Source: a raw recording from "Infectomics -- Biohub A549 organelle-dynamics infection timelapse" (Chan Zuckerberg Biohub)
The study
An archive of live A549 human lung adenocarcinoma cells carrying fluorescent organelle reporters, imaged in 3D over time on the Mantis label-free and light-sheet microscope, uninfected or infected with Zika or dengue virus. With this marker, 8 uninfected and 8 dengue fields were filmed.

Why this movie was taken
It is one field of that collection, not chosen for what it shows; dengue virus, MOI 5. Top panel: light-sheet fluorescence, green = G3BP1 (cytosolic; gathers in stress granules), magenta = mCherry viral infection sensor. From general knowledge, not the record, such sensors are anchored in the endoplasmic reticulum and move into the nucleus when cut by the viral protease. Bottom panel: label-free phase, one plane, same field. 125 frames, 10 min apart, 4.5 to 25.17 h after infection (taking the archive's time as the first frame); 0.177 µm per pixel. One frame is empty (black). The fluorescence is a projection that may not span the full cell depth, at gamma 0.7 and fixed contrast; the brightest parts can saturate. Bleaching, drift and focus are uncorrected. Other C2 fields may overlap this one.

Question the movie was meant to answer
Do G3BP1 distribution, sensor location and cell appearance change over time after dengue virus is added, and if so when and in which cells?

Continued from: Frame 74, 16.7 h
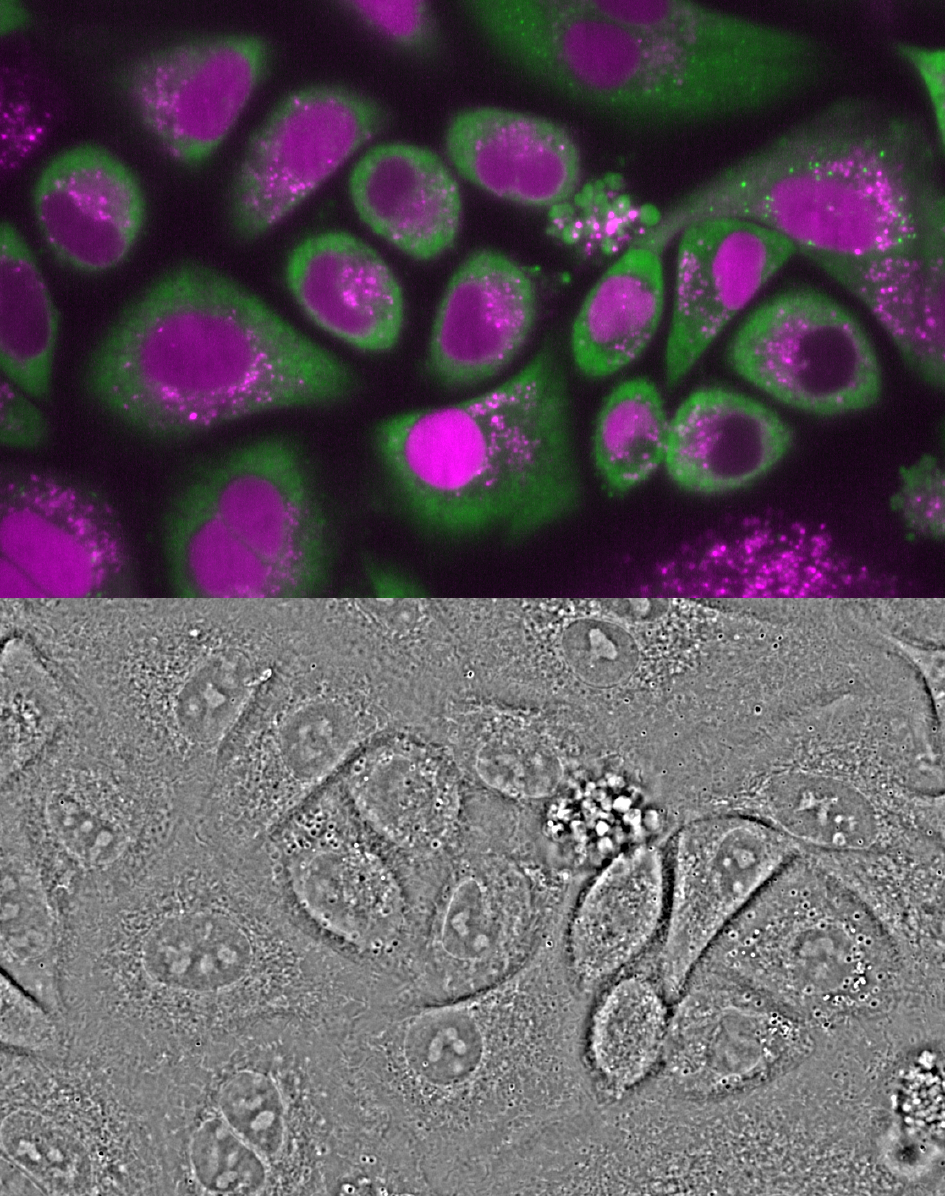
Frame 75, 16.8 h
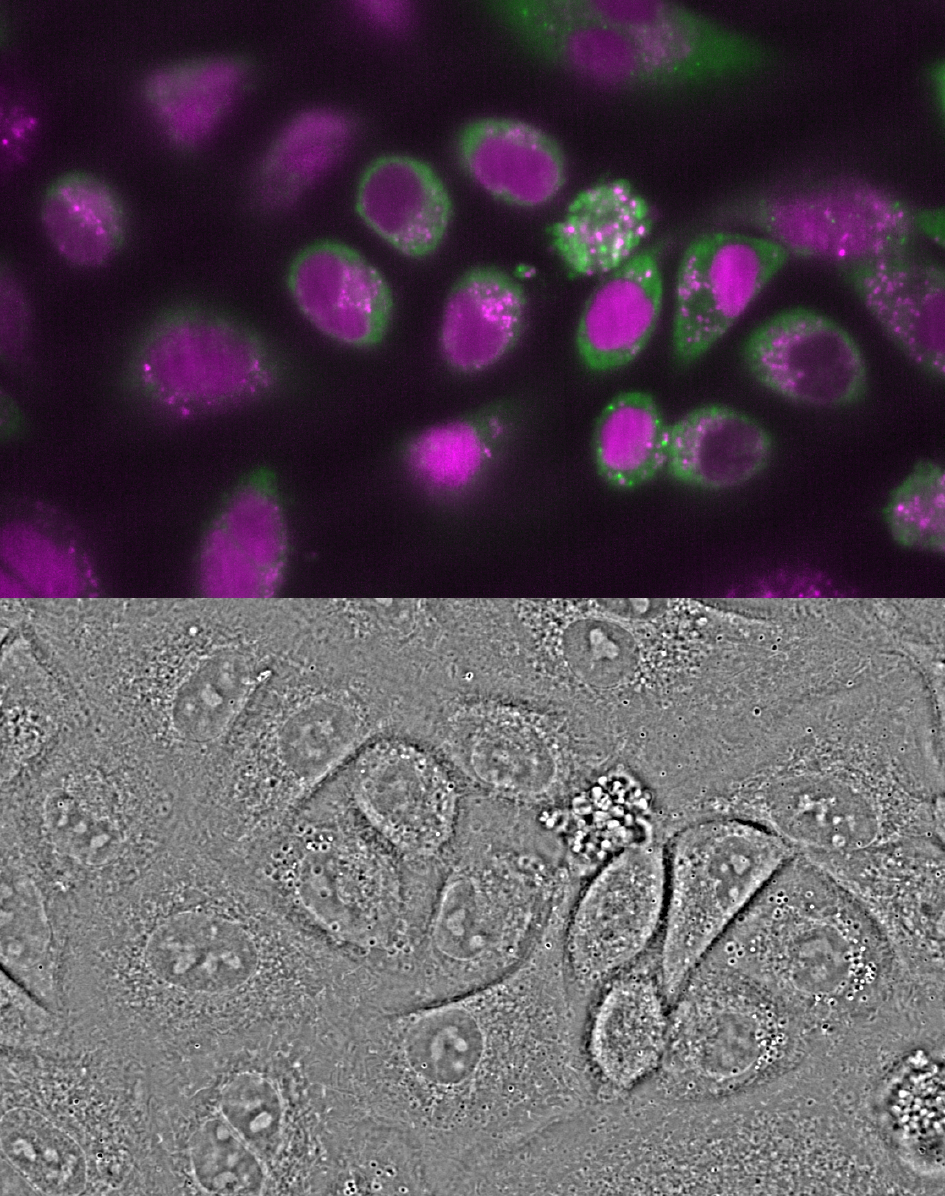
The cells probably change little in these ten minutes. Phase shows the same outlines, nuclei and nucleoli, while fluorescence loses the thin cytoplasm of spread cells and keeps that of tall, compact ones. The light sheet has evidently shifted to sample higher in the layer, so the apparent loss of G3BP1 is not degradation or shutdown.

The large cell below the central daughters now shows little beyond a blurred, still strong nuclear signal, suggesting it is flat around its nucleus. That makes thickness a weaker explanation for its nuclear sensor, and cleavage somewhat more plausible. The brighter nuclei of the oval cell and the small cell below it cannot be read as new cleavage.

That small cell also shows several bright G3BP1 foci near its edge. They could be stress granules, or surface protrusions newly in focus; persistence must decide. The dead cell appears as a fuller mound of fragments, still retaining both reporters.

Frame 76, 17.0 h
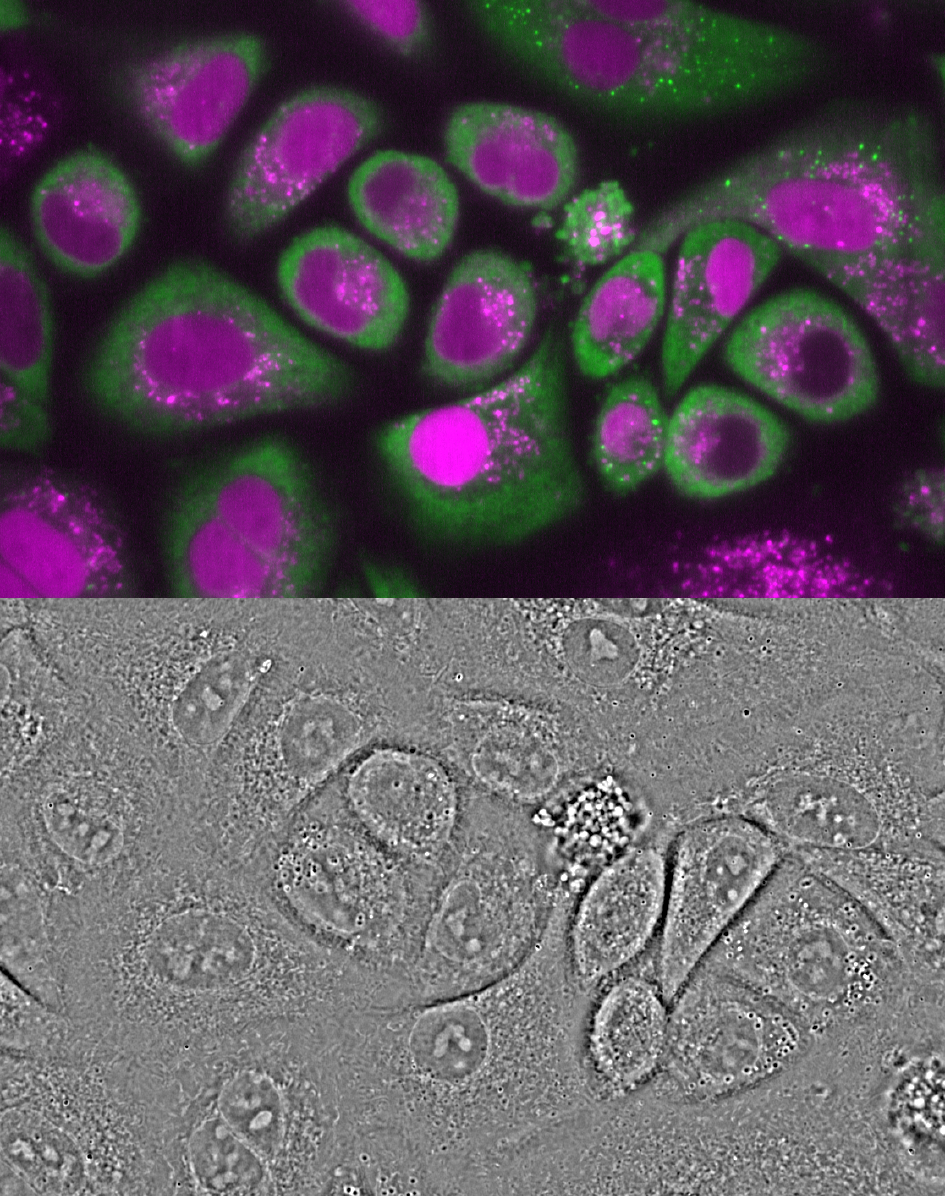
The cells' apparent loss of cytoplasm was optical: with the sheet back lower in the layer, G3BP1 again fills their spread bodies, while phase shows almost no change in shape.

The large cell below the central daughters shows the field's strongest nuclear sensor, near saturation, while most neighbours stay moderate and the two round cells at the right of the cluster have dark nuclei. So cell-specific a rise fits viral protease releasing the reporter into the nucleus, though infection is still unproven. Its G3BP1 stays diffuse, so it shows no stress granules. The oval cell and the small cell below it have dimmer nuclei again, confirming that their brightness at 16.8 h was no new cleavage.

The binucleate upper cell again carries many discrete G3BP1 foci, a few already visible at 16.8 h, suggesting a second round of stress-granule assembly. Foci also persist in the large right-hand cell and the small cell; in the latter, some now lie within the cytoplasm, favouring granules over surface protrusions.

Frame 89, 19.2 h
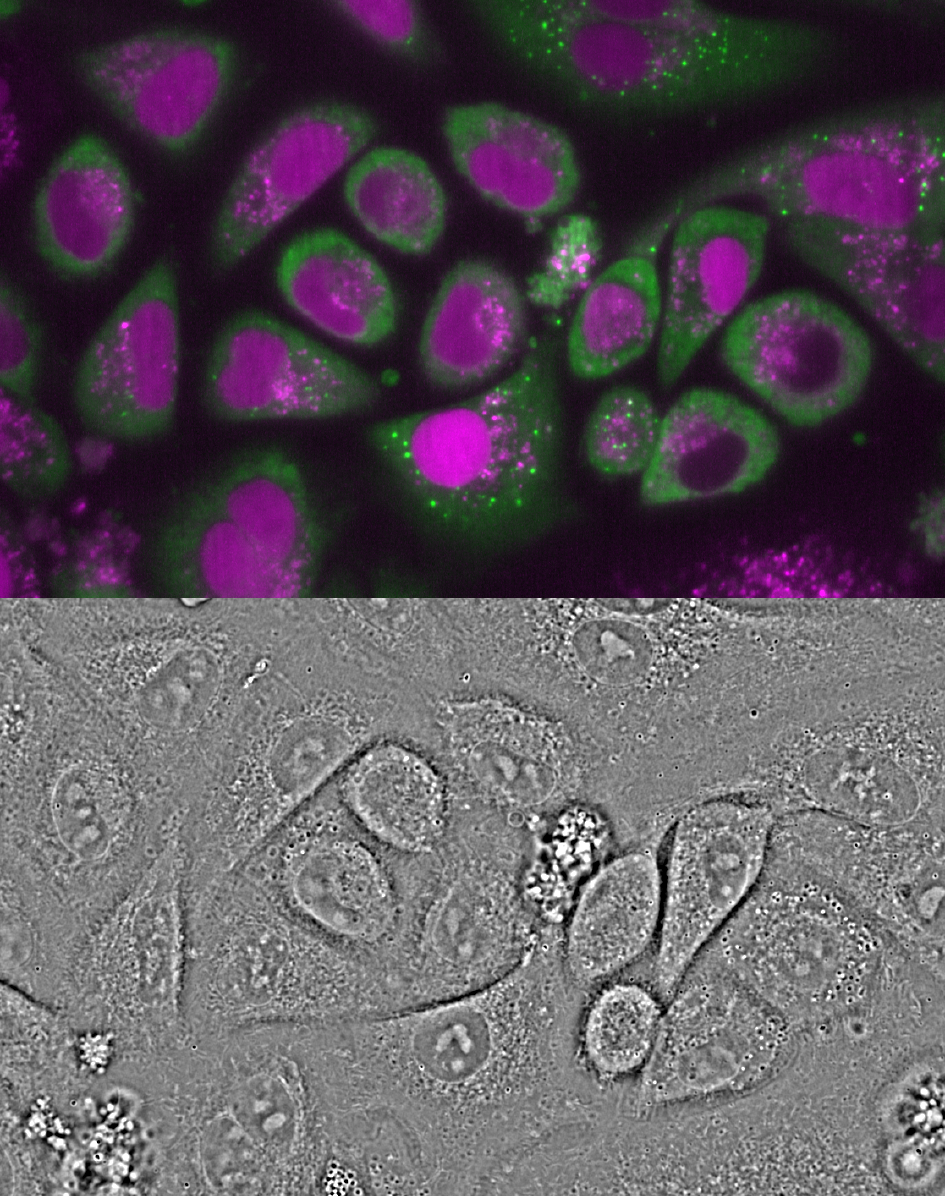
The large cell below the central daughters, still the field's strongest nuclear-sensor cell, now also assembles stress granules. Its G3BP1 was diffuse at 17.0 h, but fine cytoplasmic foci are clear by 18.2 h, and by 19.2 h several are larger and brighter, probably through growth or fusion. Nuclear sensor rose hours earlier, so viral protease activity followed by a translation block, perhaps through PKR sensing viral RNA, is plausible. The binucleate upper cell and the large right-hand cell keep their foci too. Their nuclei have also gained sensor since early in infection, about fivefold from a very low start in the first and about twofold in the second, but remain far below the strong cell's. Granules therefore do not track the amount of nuclear sensor.

The large left cell still divides: its nucleus is intact at 17.3 h, a chromosome plate separates two sensor clusters at 17.7 h, and two daughters have re-forming nuclei by 18.2 h. Small G3BP1 foci appear in both by 18.5 h and mostly fade by 19.2 h, suggesting brief stress.

The lower-left sensor-only cell contracts at 17.2 h and blebs apart by 17.3 h, probably by apoptosis. Its nuclear sensor had climbed about fourfold between 9 and 17 h without a division, so infection followed by death is plausible, though the cause is unproven.

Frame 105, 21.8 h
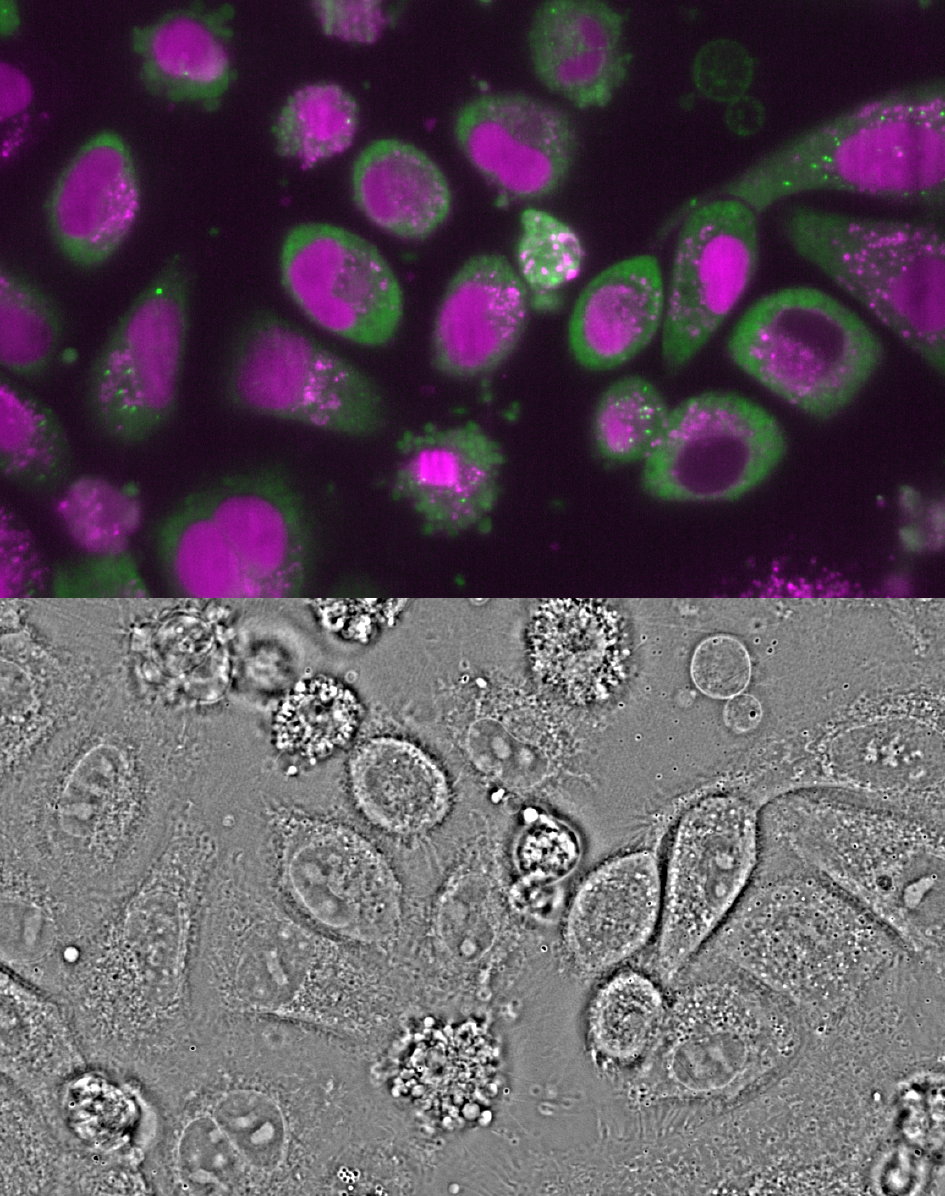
Death now spreads through the field: at least four cells break into blebs, most probably by apoptosis. The binucleate upper cell, still granule-bearing at 19.7 h, contracts onto retraction fibres by 20.0 h and blebs apart by 20.2 h. The narrow cell at the upper left collapses by 20.5 h and its upper-left neighbour by 21.8 h. The large cell below the central daughters keeps bright granules and strong nuclear sensor through 21.0 h, then rounds and blebs by 21.3 h; its nucleus shrinks to a dense, sensor-filled block, as chromatin condensation would produce.

It is the strongest-sensor cell to die, so infection, translation block and death form a plausible sequence. The other three also die after their nuclei gained sensor, about fivefold from a very low start in the binucleate cell, threefold in the upper-left neighbour and less than twofold in the narrow cell. That supports viral protease activity before death without establishing dengue as the killer. Granules do not dictate immediate death: the large right-hand cell keeps its foci and survives, and the triangular left cell gains a few from 19.7 h.

Swollen vesicles beside the binucleate cell's remains lose luminal G3BP1 by 21.5 h, probably by leakage.

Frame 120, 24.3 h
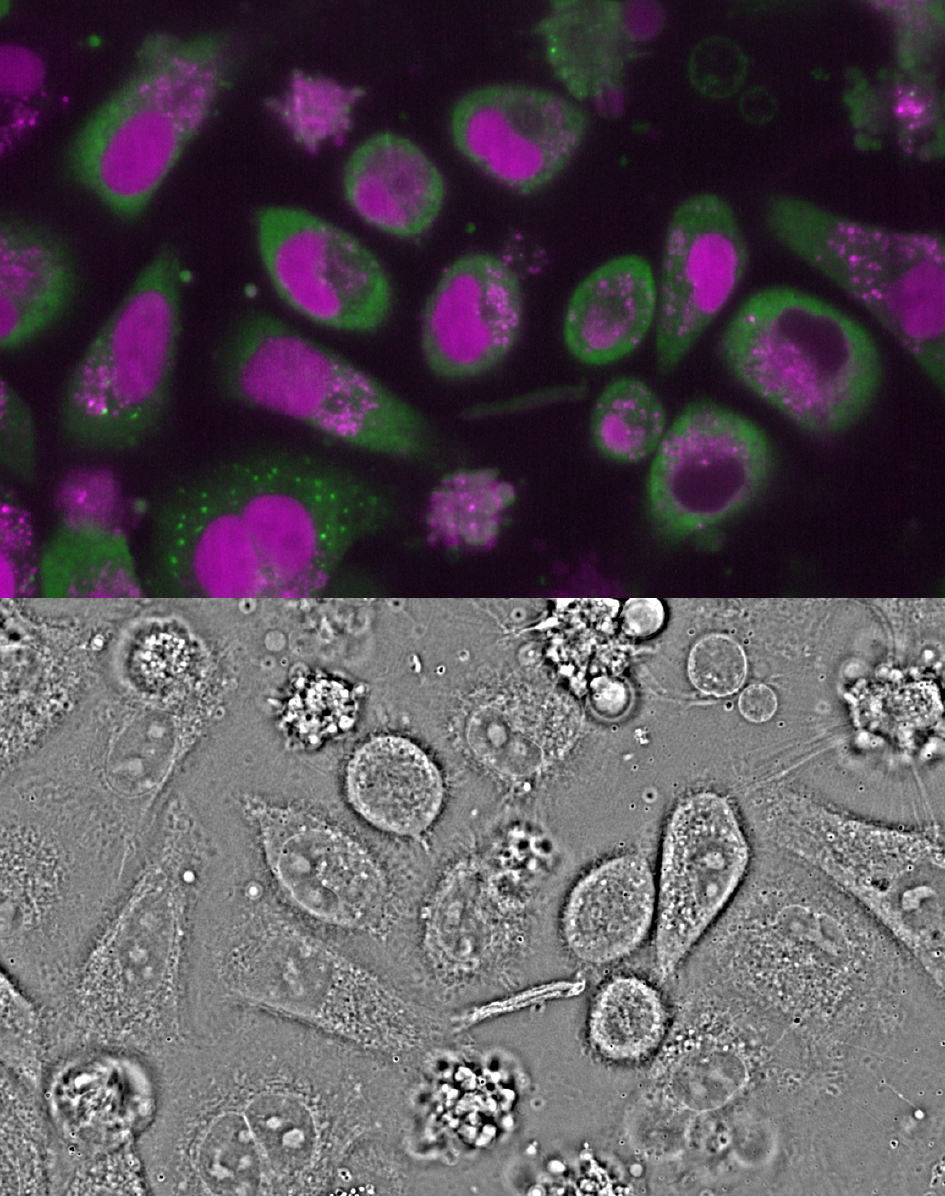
Stress and death both advance. The large lower-edge cell with two nuclei, re-joined from sister cells earlier, assembles many discrete G3BP1 foci between 23.5 and 23.8 h, and they persist at 24.3 h, as expected for stress granules. Its nuclear sensor is strong but shows no new rise as they form, so viral cleavage as the trigger remains unproven. The triangular left cell keeps its few foci.

The large right-hand cell still holds its foci at 23.8 h, then contracts onto retraction fibres and blebs apart by 24.3 h, probably by apoptosis. The broad sensor-only cell at the lower edge is lost earlier: between 23.2 and 23.3 h its spread body and puncta vanish, and rounded, bead-like debris appears, so it probably died and detached.

Older corpses lose their contents. The cell below the central daughters extrudes its sensor-filled nucleus or a large bleb by 22.2 h; that body drops from view at 22.8 h, returns bright at 23.0–23.3 h, probably shifting in depth, and is gone by 23.5 h with most of the G3BP1. The stretched cell's remains lose G3BP1 between 23.0 and 23.2 h but keep sensor puncta. Membrane rupture (secondary necrosis) probably releases soluble protein while vesicle-bound sensor stays.

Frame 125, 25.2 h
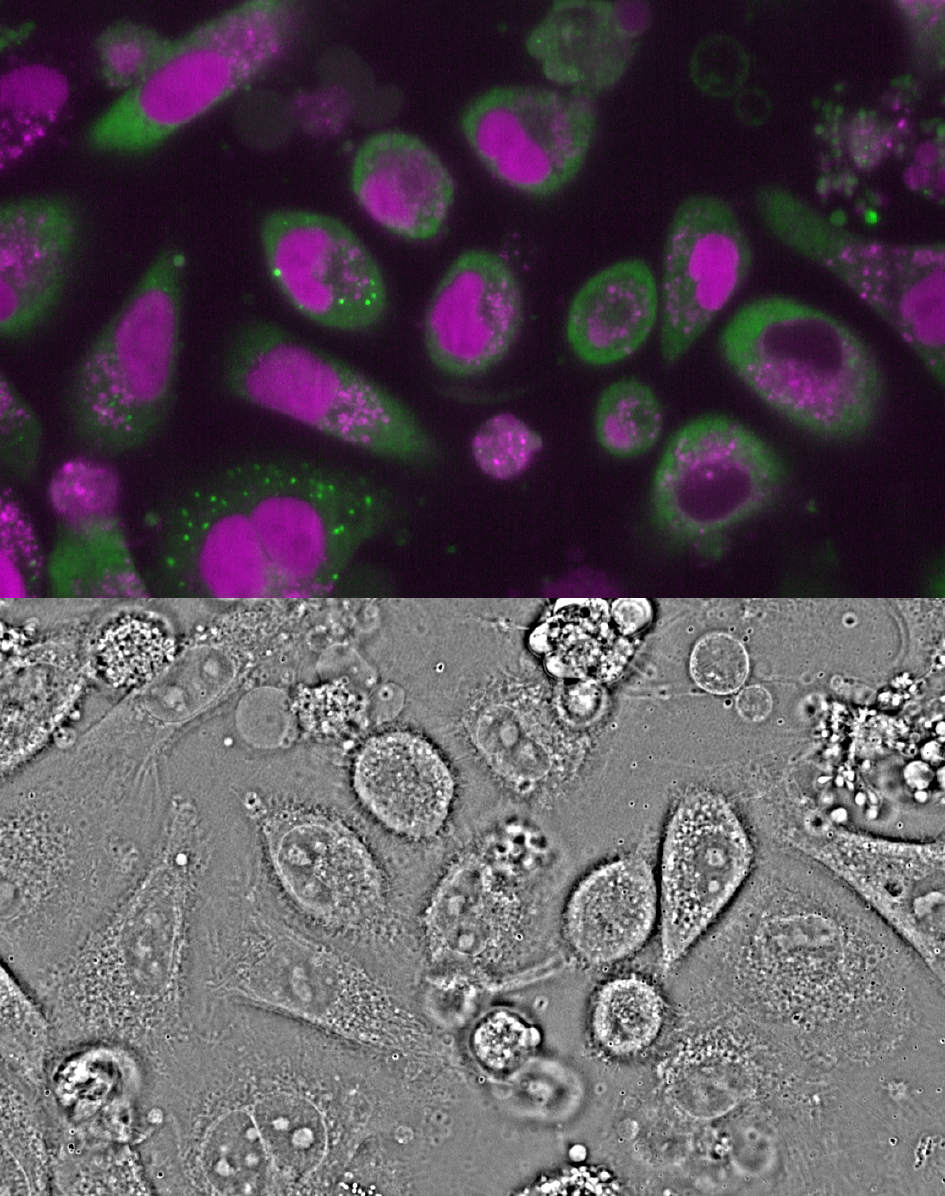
The oval cell with the indented nucleus, right of the triangular cell, switches abruptly into stress-granule assembly. Its G3BP1 is still diffuse at 24.7 h, but by 24.8 h many small foci crowd both ends of the cytoplasm, and by 25.2 h fewer, more distinct foci remain. Rapid condensation followed by fusion or partial dissolution would explain this. Its nuclear sensor is strong but does not rise, so viral cleavage as the trigger stays unproven. The lower-edge cell keeps its granules for over an hour, while the triangular cell's few foci become hard to see.

Corpses keep degrading. The right-hand cell's blebs scatter, and by 25.2 h the upper-left corpse has pale, swollen vesicles and weaker sensor, as expected when membranes fail in secondary necrosis. The corpse below the central daughters becomes a compact, sensor-rich sphere beside pale ghosts.

The upper-left living cell elongates and shifts, and two right-hand cells still have dark nuclei, so responses remain strikingly uneven at the end of the movie.

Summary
These A549 cells pass from growth to stress and death, each on its own schedule. At least ten cells divide between about 5 and 18.2 h, so spindles and cytokinesis still work, although one lower-left pair becomes a single cell with two nuclei by 15.3 h. Nuclei lose sensor at envelope breakdown and regain it afterwards, without any need for viral protease. Apart from division, nuclear sensor climbs from about 8–10 h in most cells, roughly two- to sixfold by 17.0 h. The large cell below the central daughters leads throughout and reaches near saturation.

G3BP1 starts diffuse and condenses into probable stress granules when translation presumably stalls: briefly in the binucleate cell at 11.0 h, again there from 16.7 h, and later in other cells. The strong-sensor cell forms granules by 18.2 h and dies by 21.3 h.

Blebbing deaths, probably apoptotic, begin at 13.7 h, and at least nine cells are lost by 24.3 h. Corpses then lose G3BP1 as their membranes probably fail. Several survivors carry granules late, two of them at 25.2 h.

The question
Largely answered, with limits. G3BP1 becomes punctate in a minority: compare 4.7 h with 17.0 h (binucleate and large right-hand cells), 19.2 h (strong-sensor cell) and 25.2 h (oval and lower-edge cells). Its overall dimming also occurs in uninfected wells, so bleaching probably explains much of it. Nuclear sensor rises in most cells, strongly by 12–14 h in the leading cell and clearly in its neighbours by 17.0 h. Nuclei in two uninfected fields stay dim to the end, while a second dengue field shows the same rise, so this change fits viral protease; elsewhere such a reporter enters nuclei from about 8 h, half-maximally near 14 h (PMC9640912). Phase shows division giving way to death. The uninfected fields show at most two deaths, but one of their cells also forms persistent G3BP1 foci from about 23.7 h, so granules alone do not mark infection. No cell has an independent infection marker, so no single death or granule can be pinned on dengue.

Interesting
1. The binucleate cell assembles G3BP1 foci, dissolves them within an hour, then rebuilds them. This could be a stress response switching on and off, as reported for hepatitis C virus (PMC4996823), with few, sporadic oscillating granules also reported in dengue (PMC5225315). Confidence is moderate, because a focal shift might mimic the gap. Faster full-depth imaging with a second granule marker and a PKR inhibitor would test it.

2. The two right-hand cells whose nuclei stay dark to 25.2 h, without clear granules or death, are sisters from the division at 9.5 h. Their mother may have escaped infection, or the lineage may restrict the virus or cleave the sensor poorly. The contrast and kinship are fairly certain, the cause unknown. Staining such sister pairs for viral RNA and NS3 would separate these options.

3. No new division is identified after 18.2 h, while deaths increase. Uninfected cells still divide at 21–23 h, so light damage or time in culture alone is a weaker explanation, and infection might arrest the cycle. Small numbers, crowding and early synchrony keep confidence low. Cell-cycle and caspase reporters across many infected and uninfected fields would test it.

